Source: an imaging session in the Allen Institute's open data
# Visual cortex holds a still picture, and then its negative

A mouse near the start of training sat for an hour in front of motionless stripes and all but ignored them. Its primary visual cortex (V1) kept a detailed record anyway. Neurons signalled where the light and dark bars lay, and went on doing so for as long as the picture stayed. When the picture changed, the signal for stripe position turned over into a faint negative of itself, which persisted underneath the next image. The closest familiar thing is an afterimage.

This record rode on a restless background. About every three seconds, nearly the whole local population dropped into a lull and pulsed at close to 4 Hz. And over the hour, dozens of cells reversed which stripe position they preferred while keeping their preferred orientation, probably because the eye moved.

All measurements below come from one session in one mouse. Findings from other work and guesses about mechanism are marked as such.

## The circuit and the experiment

Signals from the retina pass through the thalamus and enter V1 mainly in layer 4, which feeds layers 2 and 3 above it. In the textbook scheme, "simple" cells respond to a bar of the right orientation in the right place. "Complex" cells pool many simple cells, keeping orientation and discarding exact position. A motionless grating separates the two, because it holds each bar over one patch of retina while the eye is still.

The mouse, a seven-month-old male, made the calcium indicator jGCaMP8s in both excitatory and inhibitory neurons, concentrated in their cell bodies. A two-photon microscope followed 3,558 neurons, 9.5 times a second, in eight planes 400 µm wide and 54 to 328 µm deep. The top plane was sparse, as expected of layer 1. Small, tightly packed cells at about 208 to 250 µm may mark layer 4, and larger ones at the bottom the top of layer 5. These layer names are inferences from appearance, and layer 4 is usually placed deeper, near 350 µm.

The task was to lick when a static grating switched between vertical and horizontal. There were 380 gratings with no gaps between them, each lasting a median of 8.3 s and at most 30 s. Each orientation came in two versions, one turned by 180° relative to the other. I call these twins. Turning a grating this way keeps its orientation and can move its bars, so I take the twins to differ in stripe position; the images themselves were not available. The task treats twins as the same thing. Five minutes of grey screen came before and after, and a short film ended the session.

The mouse was not performing. It earned one reward, and it licked within a second of none of the 340 changes that brought no water. After the opening trials, a free drop came on every eleventh change, and the mouse licked after only 19 of those 33 drops. Its wheel moved 6% of the time. This is therefore V1 in a mostly motionless animal that was not using what it saw.

## 1. Neurons signal where the stripes are for as long as they stay

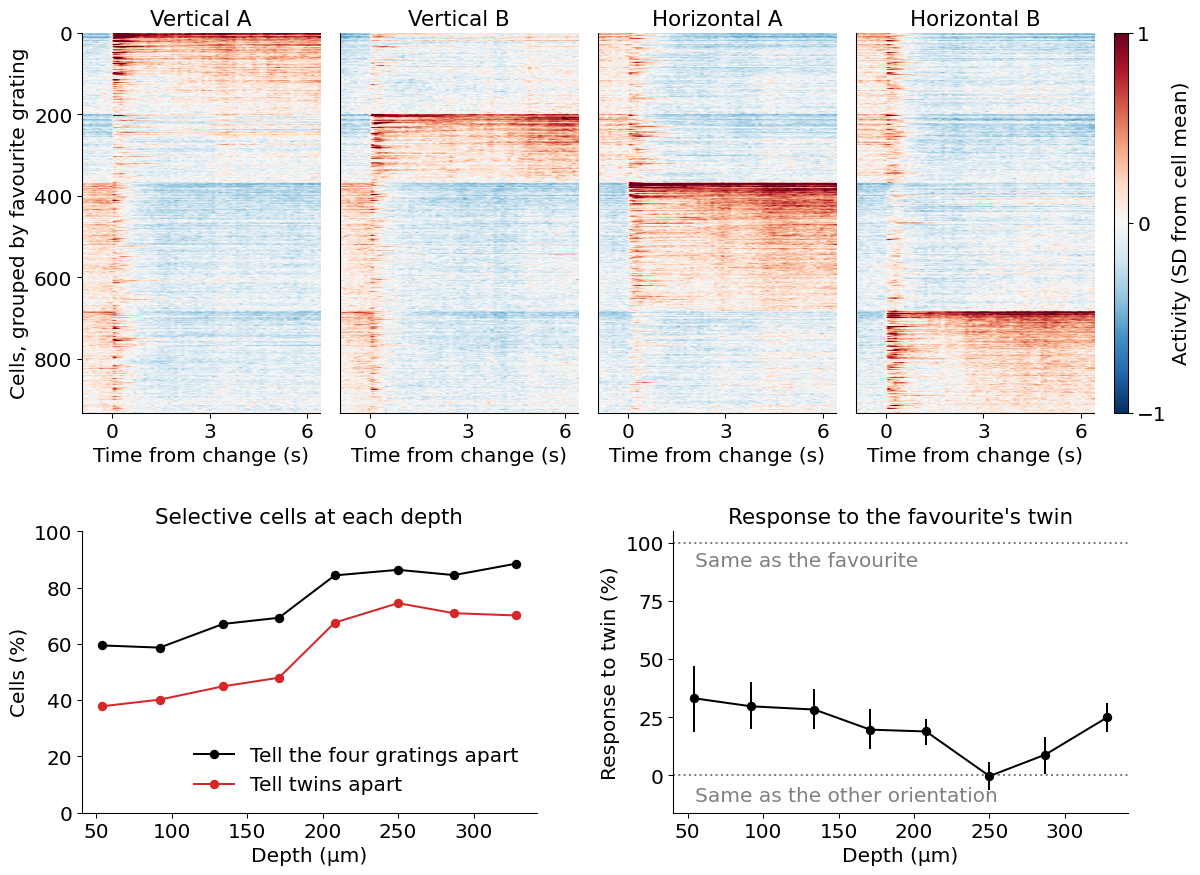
The upper panels show 932 strongly selective cells, chosen on half the trials and displayed on the other half. They fall into four groups, one for each grating. Cells that cared only about orientation would have formed two.

Across the whole population, 75% of cells distinguished the four gratings and 57% distinguished at least one pair of twins. No cell passed with shuffled labels. Subtracting all the surrounding glow from other neurons left 72% and 53%. Most individual preferences were modest: grating identity explained a median 10% of a selective cell's trial-to-trial variation. Together, though, the cells identified the grating on 94% of held-out trials and its orientation on every one.

For the average strongly selective cell, the twin of its favourite was little better than a grating at right angles. On a scale where the other orientation is zero and the favourite is 100, the twin scored 17 (about 10 for horizontal favourites and 28 for vertical). The score was about 30 in the top three planes, zero at 250 µm, and 25 at the bottom. If 250 µm is layer 4, that profile fits the classical scheme, with strict position coding where thalamic input arrives and some pooling above and below. Even the upper cells, however, were far from indifferent to position.

Selective cells grew more common with depth, from 59% in the top two planes to 84–89% in the bottom four. Reliable responses to the film did likewise, from 30% of cells at 92 µm to 90% at 287 µm. Differences in signal quality could contribute, but a similar rise in responsiveness has been reported before (O'Herron et al., 2020, eNeuro).

Each change set off a burst of population activity that was over within about a second. In spikes inferred from the calcium signal, the differences between gratings fell with it to about a third of their initial size, and then held that level through 10 to 15 s. The slower calcium signal in the figure blunts the burst and hides most of this fall. What remained was ample. In the 34 longest presentations, a single tenth-of-a-second snapshot taken more than 15 s after the change still identified the grating 94% of the time.

Yet average inferred spiking in the still mouse was no higher with gratings than with grey. This is partly because gratings came with more of the lulls described below; between lulls, spiking was about 10% higher. A lasting image mainly changed which cells fired. Sustained thalamic input balanced by local inhibition would do this, although tiny eye movements may also have refreshed the image.

## 2. Each grating leaves a negative of itself

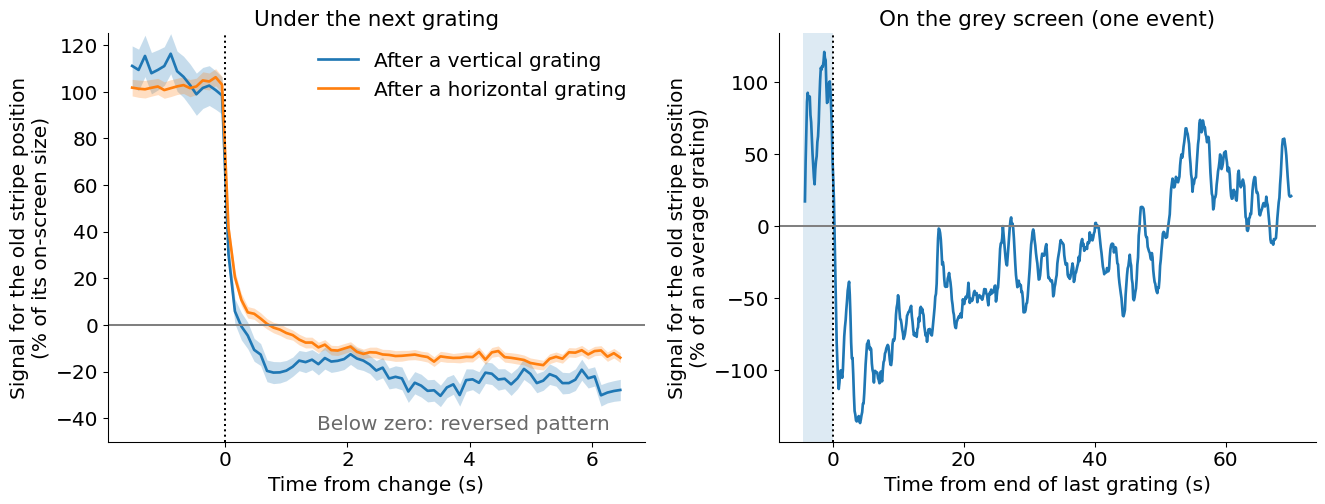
Every grating was followed by one at right angles, so the stripe position of the old grating was no longer anywhere on the screen. The cells still carried it, with the sign reversed. Within about a second of the change, the population began to carry a weak copy of the pattern for the old grating's twin (left panel).

Between 3 and 6.5 s after the change, this reversed signal was 25% of its on-screen size after vertical gratings and 13% after horizontal ones. It had the reversed sign on 76% and 81% of changes, and it was not shrinking at 6.5 s. Activity 4 to 6.5 s into a new grating revealed which twin had come before on 78% of trials for vertical twins and 94% for horizontal, where chance is 50%. Longer gratings left stronger negatives (rank correlations of 0.27 and 0.20). Two gratings further on, traces of about 5% remained. The effect was largest at 250 µm, the depth where position coding was strictest.

Lingering calcium cannot explain this, because it would preserve the old sign. The negative was equally clear in raw fluorescence, in inferred spikes, and when the mouse had long been still.

The end of the task gave one look at the negative with no new grating on top of it (right panel). When the last vertical grating gave way to grey, the reversed signal was about as large as the signal from a real grating. It fell to half in 15 to 20 s. This is a single event, but it was roughly twice the largest swing seen later on grey, and the mouse did not move.

That event also helps to separate two mechanisms. If the recently active cells were merely tired, they would fall below their resting level and nothing else would happen. Most did fall. But of 48 cells that preferred the absent twin, 69% rose above their resting level, against half of all cells. As a group they reached about 60% of their response to the real thing. They seem to have been driven, or released from inhibition, by a picture that was not there.

My guess at the source is local adaptation early in the visual pathway. Retina that has lain under a dark bar becomes more sensitive, and retina under a light bar less so. A uniform screen then acts like a grating with the bars exchanged, which is what I assume the twin roughly to be. Retinal ganglion cells are known to produce such rebounds, and there is evidence that cortex also contributes to human afterimages (Dong et al., 2017, Scientific Reports). This session cannot locate the source or say whether the mouse saw anything.

## 3. Orientation preference holds while position preference slides

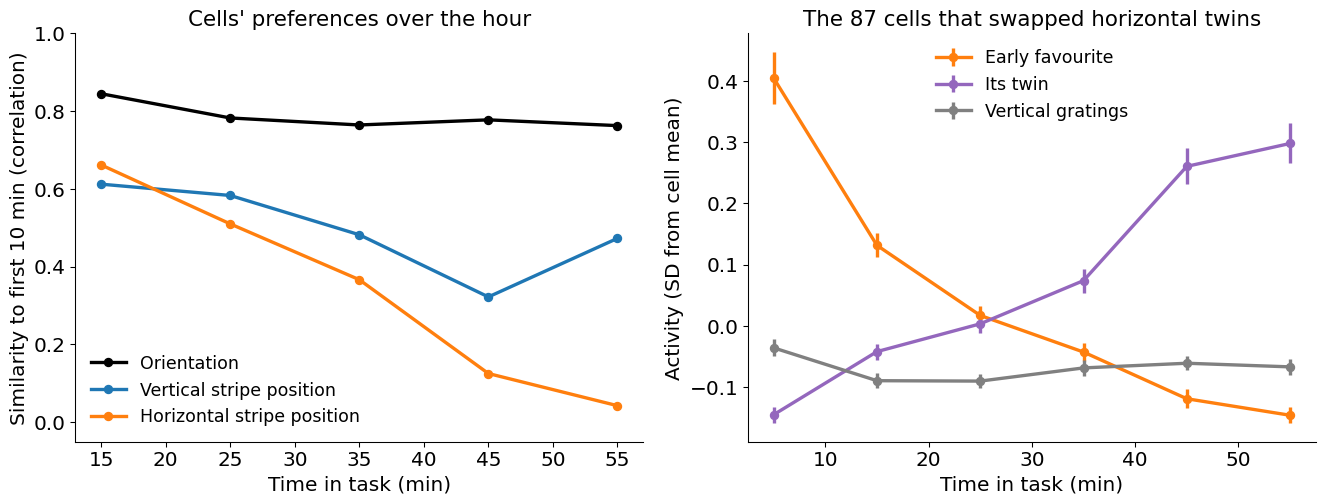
Cells kept their orientation preferences. Across the population, these correlated at 0.76 between the first and last ten minutes. Preferences between the two horizontal twins correlated at only 0.04. They had not become weak or noisy: they were as large at the end as at the start, and equally repeatable within each period (0.76). They had moved gradually, fastest at the start, to a different arrangement of cells.

Of 342 cells with a clear preference between horizontal twins in both the first and last quarter-hours, 87 reversed it. The right panel follows those cells through the crossover. By comparison, 2 of 598 cells reversed their orientation preference, and 3 of 157 reversed between vertical twins. A readout fixed in the first ten minutes still reported orientation on 98% of trials in the last ten, but named the correct horizontal twin on only 58%.

This looks like rapid remodelling of the cortical code, but my guess is that the eye moved. A slow vertical shift of gaze by about a quarter of a stripe cycle would carry horizontal bars across receptive fields, leave orientation untouched, and produce a correlation near zero. As that account predicts, cells that gained response to one horizontal twin tended to lose response to the other (correlation −0.48). A drifting focal plane is a poor explanation, since the planes shifted by about 2 µm at most and the same 87 cells kept their orientation preferences (0.79).

The vertical twins were unsteady in a different way. Their patterns wandered back and forth over minutes, and they accounted for 20 of the population's 22 errors in identifying gratings. They also jumped when the mouse moved. Across 24 bouts of wheel movement, the position patterns for single vertical gratings before and after correlated at only 0.03, against 0.17 across equal stretches of stillness. Horizontal patterns were undisturbed (0.24 against 0.21). Head-fixed mice move their eyes mainly horizontally, along with attempted head turns (Meyer et al., 2020, Current Biology), and such movements would displace vertical bars while sparing horizontal ones. Eye position was not available, so the evidence for both gaze explanations is indirect.

## 4. The still cortex alternates between steady firing and rhythmic lulls

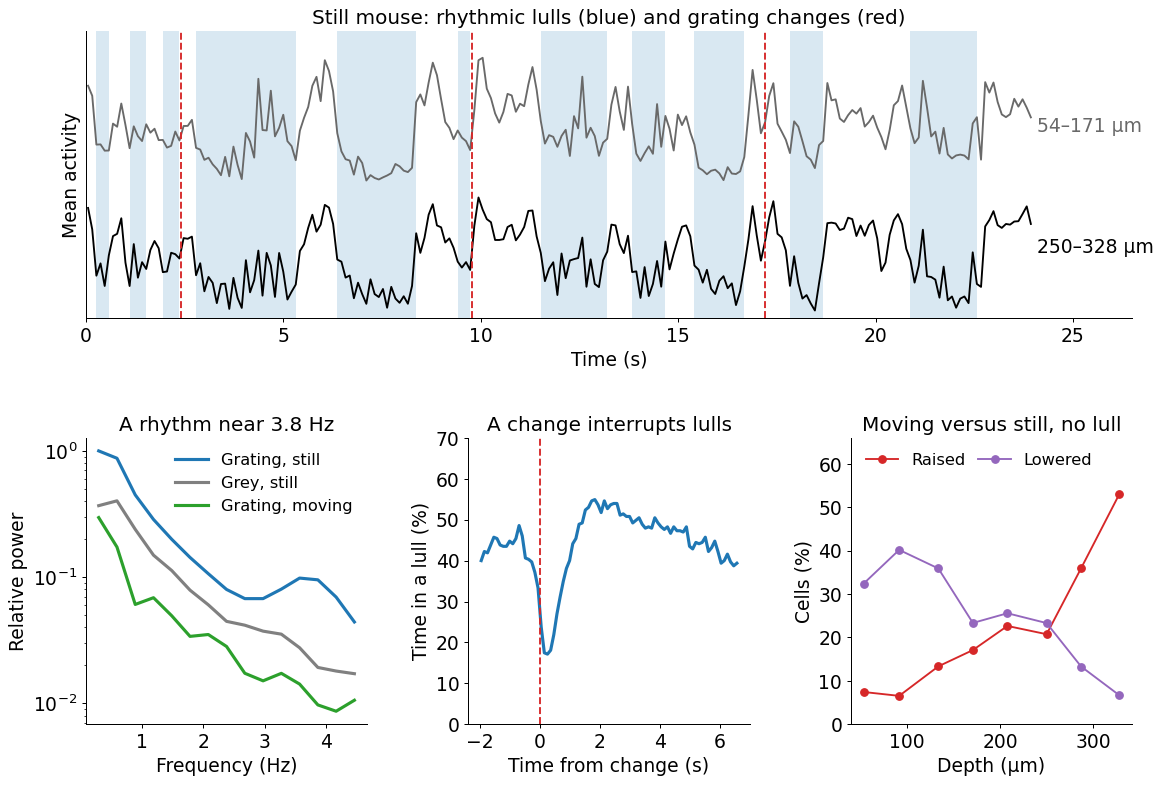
While the mouse sat still before a grating, population activity switched between two levels. The lower one took up 45% of the time. These lulls came about 18 times a minute and lasted a median of 1.3 s, counting those longer than half a second. They involved almost everything: 93% of cells were less active in them (79% with all surrounding glow subtracted), and very few were more active. Inferred spiking fell to about half in the top two planes and to about 30% in the bottom three.

Within a lull, the population pulsed at about 3.8 Hz. Activity at that frequency was 2.3 times larger in lulls than between them. With the glow subtracted, 35% of cells in the top two planes followed the beat, as did 87% in the bottom three. Virtually all of them brightened in the same half of the cycle, whereas a shaking brain should brighten some cells and dim others. The beat also appeared in successively scanned planes with the delays expected of a true rhythm at this frequency.

A grating change briefly broke the alternation. The chance of being in a lull fell from about 45% to 17% within 0.3 s, then overshot to 55% at 2 s. Movement nearly abolished lulls, to 3% of the time, and the rhythm took about half a minute to regain full strength afterwards.

Electrical recordings have described a 3–6 Hz rhythm in V1 of immobile mice, strongest in layer 4 and proposed as a relative of the human alpha rhythm (Senzai et al., 2019, Neuron). It involves rhythmic hyperpolarization of cortical cells (Einstein et al., 2017, Journal of Neuroscience) and is tied to the visual thalamus (Nestvogel and McCormick, 2022, Neuron). The lulls are very probably that thalamocortical rhythm, seen cell by cell.

Senzai and colleagues found that visual stimulation blocked the rhythm, although they and Einstein and colleagues also saw the end of a stimulus set it off. Here only the moment of change blocked it. In the still mouse, the rhythm was nearly twice as large under a standing grating as on grey. Some of this may be a rebound from each change, since during the longest gratings lulls thinned from 53% of the time at 1 to 3 s to 33% beyond 15 s. Even then the rhythm was 1.7 times its size on grey. A standing pattern may favour it. Alternatively, the mouse may have been more alert during the two grey periods, which cannot be checked without pupil size.

## 5. Lulls halve the picture without erasing it

During a lull, the differences between gratings shrank to 52% of their size between lulls. Largely the same cells carried them, with a similarity of 0.80 between the two patterns. A single snapshot identified the grating 87% of the time in lulls and 95% between them. Orientation was correct at least 99% of the time in both.

A change that arrived during a lull also got through. It evoked a pattern 90% as strong as one arriving between lulls, and the new grating could be identified at once on 91% of such trials, against 94%. Fresh input appears to pull the circuit out of its rhythm, so lulls mainly weaken the representation of what is already there.

The mouse's failure to respond therefore cannot be blamed on missing information in V1. The gap presumably lies in motivation, or in a link from seeing to licking that had not yet been learned. Collecting water held off the lulls for far longer than a change of picture did. From 1 to 5 s after a change, lulls filled 53% of the time when no water came, 40% when a drop was ignored, and 9% when it was collected. Drinking came with body movement, so this need not be a signal of reward.

## 6. Movement ends the lulls and favours deep cells

The mouse moved for only about three minutes of the grating hour, in 28 bouts that were mostly shuffles and short runs. Compared with stillness as a whole, movement raised activity in 41% of cells and lowered it in about 7%, and inferred spiking rose at every depth. This is the familiar picture of an activated V1.

Much of that increase was simply the loss of lulls. Compared with the still periods between lulls, which are by definition the active ones, movement raised the calcium signal in 22% of cells and lowered it in 26%. The balance depended on depth (lower right panel above). In the top three planes, 10% rose and 37% fell. In the bottom two, 44% rose and 10% fell. The superficial decreases were small, and in inferred spikes the top three planes were evenly split, with 16% rising and 14% falling. Total inferred spiking was unchanged in the top two planes, while it rose by 64% in the deepest.

Each cell's effect repeated across separate bouts (correlation 0.89) and survived removal of the surrounding glow, although a consistent displacement of the tissue cannot be fully excluded. The differences between gratings were about 1.5 times larger during movement than between lulls.

Movement thus seems to do two things. It ends the shared lulls, which otherwise hold down nearly every cell. It also gives deeper cells an extra lift, perhaps through stronger thalamic drive that inhibition offsets nearer the surface. With so little sustained running, locomotion cannot be separated from arousal or licking.

## 7. Activity on grey shares the cells' ties to the population, but little of the picture

Cells that followed the population closely under gratings also did so on the grey screen (correlation 0.60 across cells). The specific grating patterns, though, were barely present. Once the afterimage had passed, they accounted for 0.3% of the fluctuations on grey, far below their 5.7% under gratings. That is more than wholly random patterns captured (0.1%), but less than patterns built from shuffled grating labels (about 1%).

Cells with the same favourite grating were slightly more correlated on grey (0.037) than cells preferring different orientations (0.032), a difference that held among pairs equally far apart. Cells preferring opposite twins gained nothing from their shared orientation (0.032). The weak link between these cells at rest thus seems to respect stripe position. Common input from the same thalamic cells would have that property, as would connections between cells with matching receptive fields.

A small group of 64 cells, 1.8% of the total, was clearly more active in both grey periods than under any grating. They made up 7% of the top plane and under 2% of the rest. Most were not lifted by the 19 s of movement on grey. About a quarter, nearly all in the top four planes, rose strongly, against 7% of all cells. This minority resembles the VIP class of inhibitory neurons, which are active during locomotion and suppressed by high contrast (Millman et al., 2020, eLife). Their identity here is a guess, because the indicator did not distinguish cell types.

